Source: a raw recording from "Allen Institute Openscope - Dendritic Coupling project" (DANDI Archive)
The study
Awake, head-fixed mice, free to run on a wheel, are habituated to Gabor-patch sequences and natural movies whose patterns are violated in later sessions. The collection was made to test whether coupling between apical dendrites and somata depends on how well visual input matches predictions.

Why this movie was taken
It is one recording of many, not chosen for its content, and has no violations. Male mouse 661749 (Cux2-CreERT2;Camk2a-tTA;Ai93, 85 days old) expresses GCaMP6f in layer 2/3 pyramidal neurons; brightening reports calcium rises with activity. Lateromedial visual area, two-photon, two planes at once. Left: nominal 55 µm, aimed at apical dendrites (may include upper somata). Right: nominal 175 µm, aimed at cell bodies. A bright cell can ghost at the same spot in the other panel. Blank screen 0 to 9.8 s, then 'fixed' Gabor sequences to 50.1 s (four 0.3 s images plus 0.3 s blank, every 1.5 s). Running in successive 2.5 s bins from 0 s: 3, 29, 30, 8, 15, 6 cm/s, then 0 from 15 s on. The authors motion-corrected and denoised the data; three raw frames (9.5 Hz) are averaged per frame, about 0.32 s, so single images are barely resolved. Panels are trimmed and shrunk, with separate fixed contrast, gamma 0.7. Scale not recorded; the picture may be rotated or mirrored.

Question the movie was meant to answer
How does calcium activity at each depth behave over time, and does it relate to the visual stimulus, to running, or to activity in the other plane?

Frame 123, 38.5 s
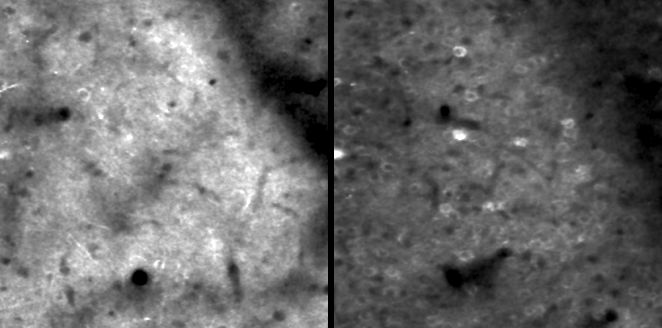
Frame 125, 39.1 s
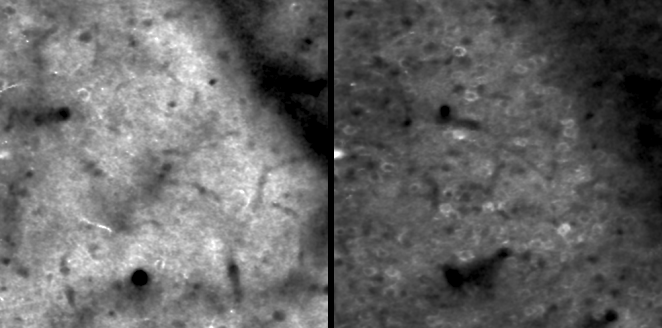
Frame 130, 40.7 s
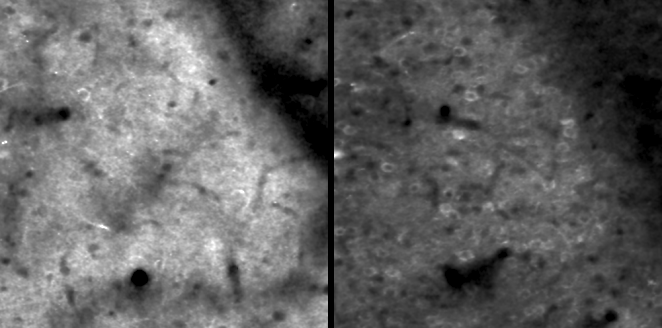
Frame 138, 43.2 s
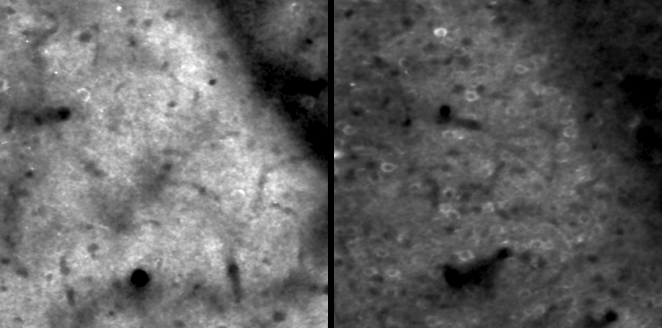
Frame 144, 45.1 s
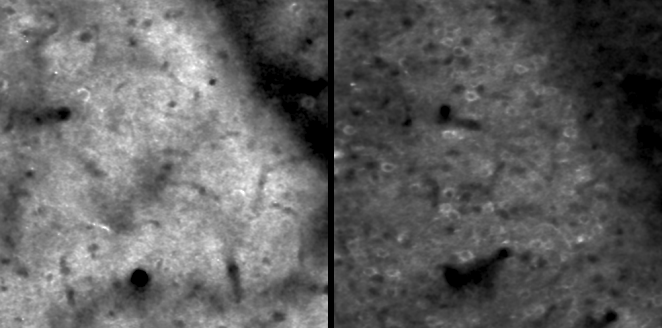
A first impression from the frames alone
Neuropil begins to follow an unchanged Gabor sequence only after a network-wide surge at rest. Seen: from 9.8 to about 37 s the neuropil shows no consistent response. From 38.3 s every sequence is followed within about 0.4 s by a rise in both planes, and this outlasts the surge, though it is weaker by 48 to 49 s. Neither stimulus type nor running changed. Inference: visual gain may have stepped up with arousal, or a gaze shift may have brought patches into the receptive fields. The weakening could be renewed adaptation or a return of the earlier state.

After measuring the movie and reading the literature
Visual cortex abruptly starts following repeated pictures
In one movie of one resting mouse, a region of visual cortex showed no consistent response to the first 18 repeats of a picture sequence, then after a burst of activity brightened more than the surrounding tissue with each of the last 8 repeats; nothing in the movie can tell whether the brain, the eye, or the true start of the pictures changed.

The deciding tests are missing: there is no eye video, display-sync trace or full session here, and my motion proxy for the clock failed. What follows is a confirmed pattern in one movie, with an untested cause.

For the first 18 Gabor sequences, upper-field neuropil shows no consistent response beyond that of the lower field: 0.013 +/- 0.053 % in the shallow plane, -0.072 +/- 0.078 % in the deep one. From 38.3 s it exceeds every earlier value in 8 of 8 sequences (shallow) and 7 of 8 (deep), fitted peak 0.36 s after nominal onset. Without subtracting the lower field the count drops to 5 and 4 of 8, and over the whole field the deep plane does not reach significance (p = 0.08). The region and the split were picked from the data. Locking is mostly regional; the surge before it is broader.

Could processing have made it? Contrast is fixed, in-plane shifts are under about 0.03 px, and saturation is 0.03 %. Averaging three raw frames blurs single images but does not create a step. The authors' denoising and crosstalk between planes were not tested; the two maps share rho 0.67, so the planes are not independent evidence. Darkest pixels also lock slightly, by about 2 raw units, too little to explain 15-18 units in the region.

On cause, a pure gain change has to explain why nothing regional was measurable before, including 4 sequences during movement, when published work expects high encoding. Four is few, and the whole upper field did rise in two of them, together with the lower field. A gaze or eyelid change would fit the local footprint. So would a stimulus that really began late: the stated onset gives no unusual step, and the largest step comes at 37.8 s. One other movie of four, a running mouse at nearly the same point of its session, also gains its 1.5 s rhythm at about 35-37 s. Against the timing account, the remaining three do not share that delay, and the first surge falls near recorded running onset. The same mouse on a later day follows sequences at rest with no late step, so rest alone does not abolish following.

I put input-side change at 55-60 % and central gain at about 32 %; this is inference. State-dependent visual encoding at rest is known (PMC12021030; PMC9481246). Left as new is one example of a regional step. The check is simple: display-sync times for this block, then eye position, eyelid and pupil around 38 s, then every surge in the session.

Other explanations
1) Late or mis-stamped Gabor start, about 28 %. For: no onset response at 9.8 s; 18 sequences without consistent locking; a second movie from almost the same place in its session (raw frames 17289 and 17335) locks about 26-27 s after stated onset. Against: the other three Gabor movies do not show that delay, and running seems aligned with activity. Missing test: display-sync times.
2) Gaze or eyelid change, about 28 %. For: regional footprint. Weak point: a similar region responds on another day, so it may simply be the responsive part of the field. Missing test: eye video.
3) Arousal or state gain, about 32 %. For: surge looks like a state change; such modulation is published for stationary mice. Against: no regional locking in the 4 sequences at 9.8-14.3 s while moving (L -0.31, -0.10, 0.27, -0.08). However, whole upper-field values at 11.3 and 12.8 s were positive (0.67, 1.13 L), with the lower field rising equally (0.76, 0.85), so a weak global response is not excluded. Missing test: pupil size.
4) Light leak from the screen: the darkest pixels also lock after 38 s (1.8-2.0 raw units), clipped at the display floor. This, and the 3 units in the lower field, allow a small uniform component; it cannot give 15-18 units in one region. Motion: shifts under about 0.03 px. Together about 5 %.
5) Chance, about 7 %: one movie, post-hoc split, 8 late sequences.

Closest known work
Nearest, PMC12021030 (opened by passage): in stationary Allen mice, spiking cascades recurring every 3-10 s modulate visual encoding, with about 2 s of high efficacy. Same: a network event at rest linked to better encoding of stimuli. Differs: electrophysiology, cyclic rather than one step lasting about 9-12 s, and running holds encoding high. Left as new: only a single example of a regional neuropil step in LM at two nominal depths, cause unknown.
PMC9481246 (opened): behavioural state, indexed by pupil, explains much of the change in responses to repeated stimuli. Differs: spikes, movie repeats, no neuropil step.
PMC5519560 (opened): V1 neuropil is reliably visually driven and state dependent. Differs: gratings, no abrupt onset.
PMC10506534 (opened): saccade-linked responses across mouse visual areas. Differs: no lasting change of stimulus following in the passages read.
PMC10192216 and PMC10860604 (opened): same stimulus family, averaged responses in the passages read.
PMC5883328 and PMC8967903 (search openings only): arousal and running effects on visual cortex.

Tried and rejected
Linear clock-rate error: not supported, since delays do not scale with raw frame number; fitted periods are 1.47-1.515 s in the three clips with clear late or sustained locking, though one of two planes of 036 gave 1.605 s. Constant 28 s offset for all movies: not supported. Image motion as a running proxy to check clock alignment: too noisy. Cycle-recurrence matrices: checker patterns not interpretable, only block means used. Soma and dendrite event phases: 20 (L) and 28 (R) late events, no clear phase preference, so cellular locking is not shown by that test. Weak modulation at 15-30 s (amplitude 0.2-0.3 %) has another phase and disappears in the regional contrast.

